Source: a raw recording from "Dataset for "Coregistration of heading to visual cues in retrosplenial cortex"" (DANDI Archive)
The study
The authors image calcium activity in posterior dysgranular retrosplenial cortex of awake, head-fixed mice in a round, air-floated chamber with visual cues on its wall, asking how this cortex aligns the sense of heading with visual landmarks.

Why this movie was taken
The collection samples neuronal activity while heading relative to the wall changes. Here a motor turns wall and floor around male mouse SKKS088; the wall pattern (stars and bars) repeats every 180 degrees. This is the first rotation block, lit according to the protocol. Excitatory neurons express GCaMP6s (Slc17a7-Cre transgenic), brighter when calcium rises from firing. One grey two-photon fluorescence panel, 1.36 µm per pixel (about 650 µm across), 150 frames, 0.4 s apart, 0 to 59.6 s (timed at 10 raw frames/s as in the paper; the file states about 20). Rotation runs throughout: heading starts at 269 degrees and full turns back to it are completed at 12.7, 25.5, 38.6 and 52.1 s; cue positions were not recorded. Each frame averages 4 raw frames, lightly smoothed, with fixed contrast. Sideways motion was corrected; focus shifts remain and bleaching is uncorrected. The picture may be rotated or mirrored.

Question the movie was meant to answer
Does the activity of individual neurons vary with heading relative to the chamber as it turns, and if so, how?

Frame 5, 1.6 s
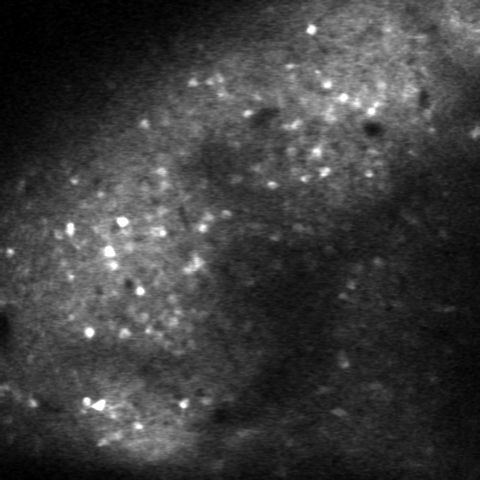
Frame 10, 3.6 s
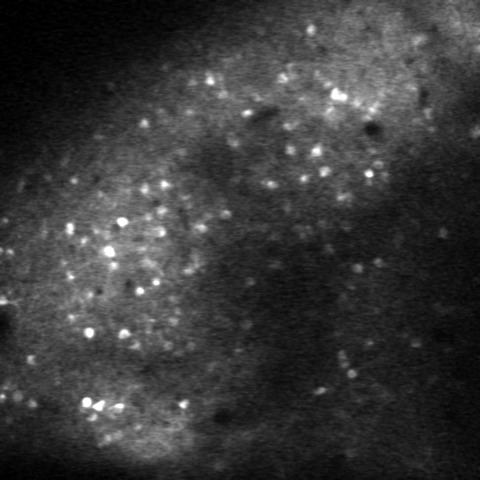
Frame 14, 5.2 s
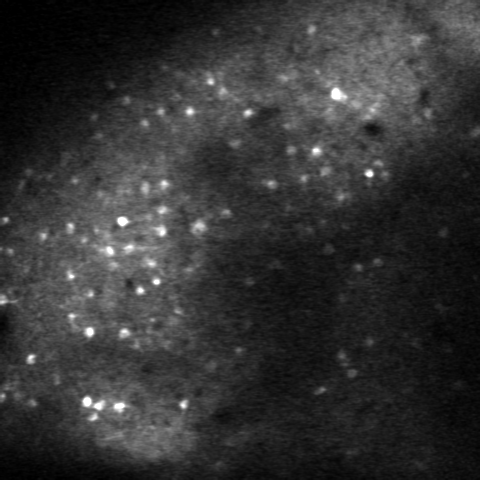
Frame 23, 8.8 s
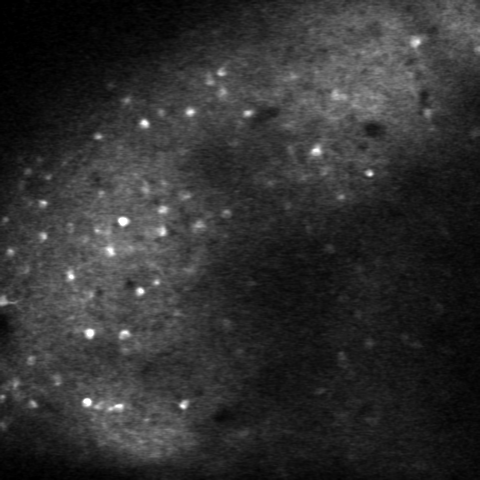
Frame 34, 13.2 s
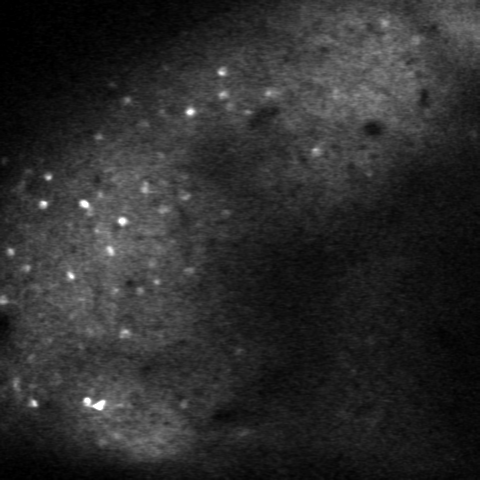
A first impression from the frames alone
A neuron the notes did not follow brightens at five successive half-turns and may lead the shared waves. In the sheets this soma is bright at 27.2, 34.0, 40.8 (moderate), 47.6 and 55.6 s, and faint or absent at 25.2, 32.0, 37.2-38.8, 44.0 and 54.4 s. From the logged turn times these fall near 2.1, 2.65, 3.2, 3.7 and 4.3 turns, close to one place in the half-turn cycle. It is also bright at 1.6 s and near 8.4 s, with weaker returns at 15.2 and 20.4 s. Its last rise comes in the half-turn near 55 s that the outer-edge candidate misses. It is already bright at 27.2, 34.0 and 47.6 s, while most neighbours are still quiet before the waves near 28, 35 and 48 s. A cell merely carried by shared arousal should not lead or respond alone. A wall that repeats every 180 degrees predicts this timing. Caveats: it was picked after viewing, sampled sparsely here, and it also stays bright for much of 1.6-8.8 s, which a narrow tuning would not give. Cue drive is an inference.

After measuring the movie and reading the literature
A neuron flickering near each half-turn, unproven cause
In 7 of 9 half-turns of a chamber whose wall pattern repeats every half-turn, one retrosplenial neuron peaked at about the same point, as landmark-responding cells are known to do, but one minute of nearly steady rotation cannot tell this from an internal rhythm of about 7 seconds, and it did not consistently lead the shared activity waves.

The cause cannot be settled with these movies: no darkness, speed change, cue position or verified heading log exists for this neuron. What is seen is one cell whose peak falls in the same quarter of the half-turn in 7 of 9 half-turns.

The pulses are real. With neuropil subtracted it rises strongly at 1.0, 7.0, 33.8, 40.6, 47.0 and 54.6 s, more weakly at 14.2 and 29.0 s. Motion does not explain them, and averaging four raw frames cannot create second-long pulses in one soma. The description was too tidy: four of its five successive returns are clear, the 27.2 s one is small, with 29 of 309 cells rising then too, and the last comes about 0.2 half-turn late.

Does the wall drive it? Half-turns resemble one another (r=0.27, p about 0.01, rank 10 of 309), as a landmark or alignment cell of the source paper would show. Much tells against certainty. Full-turn repeatability is as high (0.30), the last five half-turns alone are not significant (p=0.18), and zero-lag population regression weakens it (p=0.07). Allowing any period of 4-10 s gives p=0.21. A clock of 6.65 s does as well as heading. The circular-shift test proposed by the first reader cannot help in near-uniform rotation.

The closest comparison is rec_16005620, the same field with logged heading fixed. The same neuron remains active, and it and the population repeat best near 7.0 s. If the chamber was still, this favours an internal rhythm. But Methods describe only 5 s rests between 90-120 s blocks, so the tracker may have frozen and the movie would then support the cue. Four other rotating movies show no convincing half-turn excess (6/234, 9/97, 1/151, 8/189 cells at p<0.05), against 39/309 here.

Does it lead the waves? It precedes 3 of 7 by 0.6-2.2 s, which only 4 of 309 cells do, but coincides with one and twice fires alone. Its 1.6 s cross-correlation lead is weak (0.27, against a trough of -0.45), and about 5% of coupled cells lead as much. The window was chosen after seeing the data. A lead is possible, not shown, and causing the waves is untested.

My judgement: landmark- or alignment-type response scaled by state, 40%; internal rhythm near the half-turn period, 40%; chance in a cell chosen by eye, 17%. The nearest known result is the source paper's landmark and alignment classes; rat bidirectional cells are a second precedent. If the cue reading were confirmed, this would be another example of a reported class. Only the lead would be new, and it is unproven.

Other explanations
1. Internal state rhythm near 7 s (arousal, whisking, paw movement) that happens to match the half-turn: about 40%, not distinguishable from the cue reading. For: same cell and population repeat at 7.0 s with constant logged heading; cell-population correlation 0.39 here, 0.57 there; clock 6.65 s does as well as heading. Against: after 20 s the zero-lag population correlation is 0.02; some repeat survives lagged regression. The heading log may be a frozen tracker, since Methods describe 5 s rests between 90-120 s blocks; then 7.0 s would favour the cue.
2. Chance recurrence in one slowly fluctuating cell chosen from hundreds: about 17%. For: any-period p=0.21; rank 10 of 309. Against: AR p=0.002 at 180 deg.
3. Motion, focus, neuropil or processing artefact: under 3%. Averaging 4 raw frames and 0.7 px smoothing cannot create second-long pulses confined to one soma, but leave leads uncertain by about 0.4 s; the excerpt (600 of 1950 raw frames) limits the test to 9 half-turns and could flatter a chance run.
4. Leader of the waves, an added claim compatible with 1 or rival 1: about 6%. For: leads 3 of 7 waves, matched by only 4 of 309 cells. Against: misses the other waves, coincides once, fires alone twice; window chosen after seeing the data; about 5% of coupled cells have an equal cross-correlation lead.

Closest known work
Nearest, opened (passages): PMC10082791 (Sit and Goard 2023), same data and cortex; landmark and alignment cells with two peaks 180 deg apart. Differs: many turns, light and dark, class averages rather than one cell's missing responses. Left as new if confirmed: only the possible lead over population waves, which is not established.
PMC9761682 (opened, passages; Zhang et al. 2022): rat retrosplenial bidirectional cells in a twofold-symmetric space (48/575). Differs: freely moving, electrophysiology; persistence in darkness was tested for its tetradirectional cells.
PMC7438634 (opened, passages; Powell et al. 2020): mouse retrosplenial neurons tuned to stimulus position and modulated by locomotion; supports both cue and state drive. Differs: gratings on screens.
PMC6055052 (abstract only): model of retrosplenial bidirectional cells.
PMC7064342 (abstract only): landmark coding in mouse retrosplenial cortex.
PMC6450901 (abstract only): strongly and weakly population-coupled neurons in rat motor cortex.

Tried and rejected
Circular-shift tests of phase locking, as the reader proposed: uninformative because rotation is nearly uniform (onset concentration R=0.80 but shift p=0.89). Deconvolution at three decay constants: vector strength 0.19-0.30, not significant by shifts. Heading-warped against clock time: rotation too steady to separate them. Preserved phase order between the two same-field movies: coherence raised at 7.5-8 s but also at 11.5-12 s, and the null ignores shared state, so nothing is drawn from it. Per-cell AR screening: 51 of 309 at half-turn here, 89 of 309 at 7 s in the constant-heading movie; cells are not independent and 7 s was chosen after the scan. The half-turn search finds an excess here, but the four other rotating movies gave no convincing excess, so those negatives show limited sensitivity in one minute, not absence of landmark cells.

